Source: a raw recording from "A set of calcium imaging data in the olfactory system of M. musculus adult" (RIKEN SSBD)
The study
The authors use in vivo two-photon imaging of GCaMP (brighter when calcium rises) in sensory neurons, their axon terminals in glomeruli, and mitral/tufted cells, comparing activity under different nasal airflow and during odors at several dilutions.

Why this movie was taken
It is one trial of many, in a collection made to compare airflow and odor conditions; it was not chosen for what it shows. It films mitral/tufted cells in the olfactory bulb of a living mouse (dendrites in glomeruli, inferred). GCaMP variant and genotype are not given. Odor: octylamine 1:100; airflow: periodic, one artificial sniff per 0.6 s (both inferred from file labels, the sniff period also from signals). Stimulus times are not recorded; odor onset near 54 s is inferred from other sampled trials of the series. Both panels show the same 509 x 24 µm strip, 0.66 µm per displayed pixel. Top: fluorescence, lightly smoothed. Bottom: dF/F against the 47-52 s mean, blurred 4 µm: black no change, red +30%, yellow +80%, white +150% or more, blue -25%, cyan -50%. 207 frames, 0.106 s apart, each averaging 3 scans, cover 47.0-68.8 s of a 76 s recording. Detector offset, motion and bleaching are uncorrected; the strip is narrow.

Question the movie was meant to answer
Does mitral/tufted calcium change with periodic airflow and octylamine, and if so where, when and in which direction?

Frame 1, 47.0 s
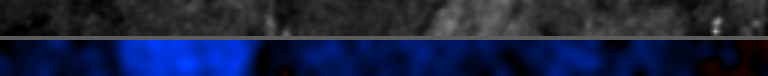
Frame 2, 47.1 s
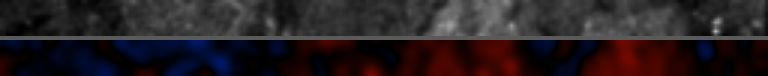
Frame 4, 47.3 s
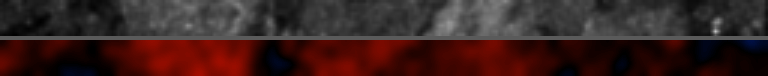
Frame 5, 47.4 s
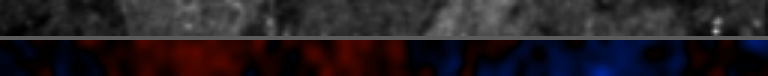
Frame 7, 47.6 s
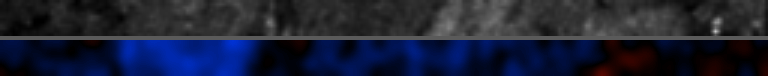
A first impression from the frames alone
A scattered set of patches alternates with the glomeruli, and the border-gap member already did so before odor. Seen: the gap spot is raised or flat when the glomeruli are low (47.0, 51.1 s) and low when they are high (52.0, 53.1, 54.4 s). After odor the gap, the far-side patch and the lower part of the domain beyond are raised together at the first domain's troughs (61.3-66.2 s), then weaken or vanish together within about 0.1 s (66.2 to 66.3 s). In the fluorescence panel a fine process in the gap stands out in trough frames, while a curved process at the first domain's edge stands out in peak frames. Inference: either a class of cells is active in the opposite sniff phase, with its contrast exposed after odor, or the tissue moves in depth with each sniff and brings different structures into focus. The change in structure makes depth motion a serious rival, and it bears on the phase reversal reported after odor.

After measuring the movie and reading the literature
Out-of-step patches look like activity, not movement
In one mouse's smell centre, a tiny spot between two signalling units brightened late relative to one neighbour at each puff of odorless air in 2 of 2 puffed-air recordings, and after the odor two neighbouring areas and a fine process joined it in roughly opposite rhythm, which looks more like nerve activity than tissue movement, although movement in depth was never measured.

Depth motion, the first reader's main worry, could not be measured: there is no structural channel or z-stack. What follows is indirect.

Mitral and tufted dendrites in this strip brighten with each artificial sniff. The claim was that scattered patches do the opposite, and that one in the gap beside the first domain did so before odor. That is there, with one correction. Before odor the lower gap spot lags the first domain by about 120 degrees in 2 of 2 periodic-airflow movies, consistently in 11/12 and 12/12 sniffs. It is late, not opposite: trough beats peak in 9/12 and 11/12, and the first count is not significant in size. The other three patches do not oppose the first domain before odor. After odor all four do, in 11/11 sniffs in each movie, and maps show whole bounded domains reversed.

Is it movement? Two continuous-airflow movies of the same field help. Three of the four patches rise after odor in 2 of 2 without a clear sniff rhythm; the lower gap spot does so clearly in only 1 of 2. In periodic trials the gap pixels that gain after odor are those that alternate. The left patch inverts its sniff pattern under the same airflow rhythm with a similar mean pattern. This makes movement a poor account of the large patches.

Several results cut the other way. The far domain's pattern does not invert pixel by pixel, and the gap's pattern is similar before and after odor, as movement would predict. A small vertical shift, under 0.2 um, remains in the gap after modelling brightness, above noise in 3 of 4 epochs. The distant landmark shows a 4% in-phase change after odor in one movie. In continuous odor pulses the gap spot is not opposite. So activity is the better reading for the left patch and far domain, and only the likelier one for the gap spot before odor. Frame averaging and blur cannot create opposite phases, and subtracting neighbouring dark tissue leaves the lag.

Cell type and mechanism are untested. The nearest work opened, PMC6597857, found clean-air inhalation suppressing 21 of 231 superficial tufted cells and 2 of 89 mitral cells, so an opposed or late member without odor is a known kind. Lasting off-responses are known too (PMC13066794). The likely source paper concerns odor and phase but was not accessible. What I did not find in the passages read is the shared reversed phase during the after-odor rise, seen here in one field with one odor. A static red marker imaged through the sniff would decide it.

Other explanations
1. Depth motion: about 10% for the left patch and G4low, about 25% for the lower gap spot before odor. For: not measurable here; the gap sniff pattern before and after odor is similar (r 0.85, 0.90), as motion would give; image gradients explain 0.34 and 0.24 of it (0.01-0.06 in the left patch, up to 0.11 in G4). Raw tracking gave sniff-locked y shifts of 0.29-0.62 px in the gap, 0.42 px in the right window (main, after odor), 0.47 in G1 and 0.35 in G3 (movie 40, after odor), all windows with changing brightness. Modelling brightness in the gap leaves y 0.145, 0.276, 0.177 and 0.165 px, above n95 in 3 of 4 epochs (at most 0.18 um); x is below n95 in 4 of 4; an injected 0.5 px is seen as an increase. The right landmark, about 288 um away, moves at most 0.09 px, above noise in several fits. Against: points 1-4 for the large patches. A shift under 0.2 um seems too small for a 14-36% change in a 6 um spot (inference).
2. Bleed-through from neighbours: about 3%. Subtracting dark gap tissue leaves the gap phase at about -127.
3. Display or baseline artefact: about 1%. Measurements use the gray panel.
4. Averaging, excerpting or aliasing: about 1%. Three-scan averages give 5.7 samples per sniff and smoothing can blend neighbours, but neither makes opposite phases; an aliased heartbeat should also appear with continuous airflow, where the gap spot shows none before odor.

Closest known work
Nearest opened: PMC6597857 (passages). Artificial inhalation with two-photon GCaMP6f; clean-air inhalation alone suppressed 21 of 231 superficial tufted and 2 of 89 mitral cells. Same: opposite-going sniff signals without odor. Left as new: the reversal of neighbouring patches after odor.
PMC7378796 (passages): mitral calcium peaks spread broadly over the sniff. Differs: natural breathing; no after-odor reversal in the passages read.
PMC13066794 (passages): odor-off responses in mouse bulb are anticorrelated with on responses and persist. Differs: no sniff-phase analysis in the passages read; here the left patch and G4low also rose during odor.
PMC8059884 (passages): clean-air inhalation can lower glutamate signals in a glomerulus. PMC5179112, PMC9008203 (passages): general respiratory phase.

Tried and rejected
Raw window registration as a motion measure: changing brightness mimics shifts. Replaced in the gap by a fit with brightness terms, which still leaves a small y residual. Single frames before odor: too noisy. Peak-trough counts alone understate a 120 deg lag, so cycles were also tested on their own phase. Simple correlation of the gap with G1 before odor: only r -0.31. Source paper search failed.

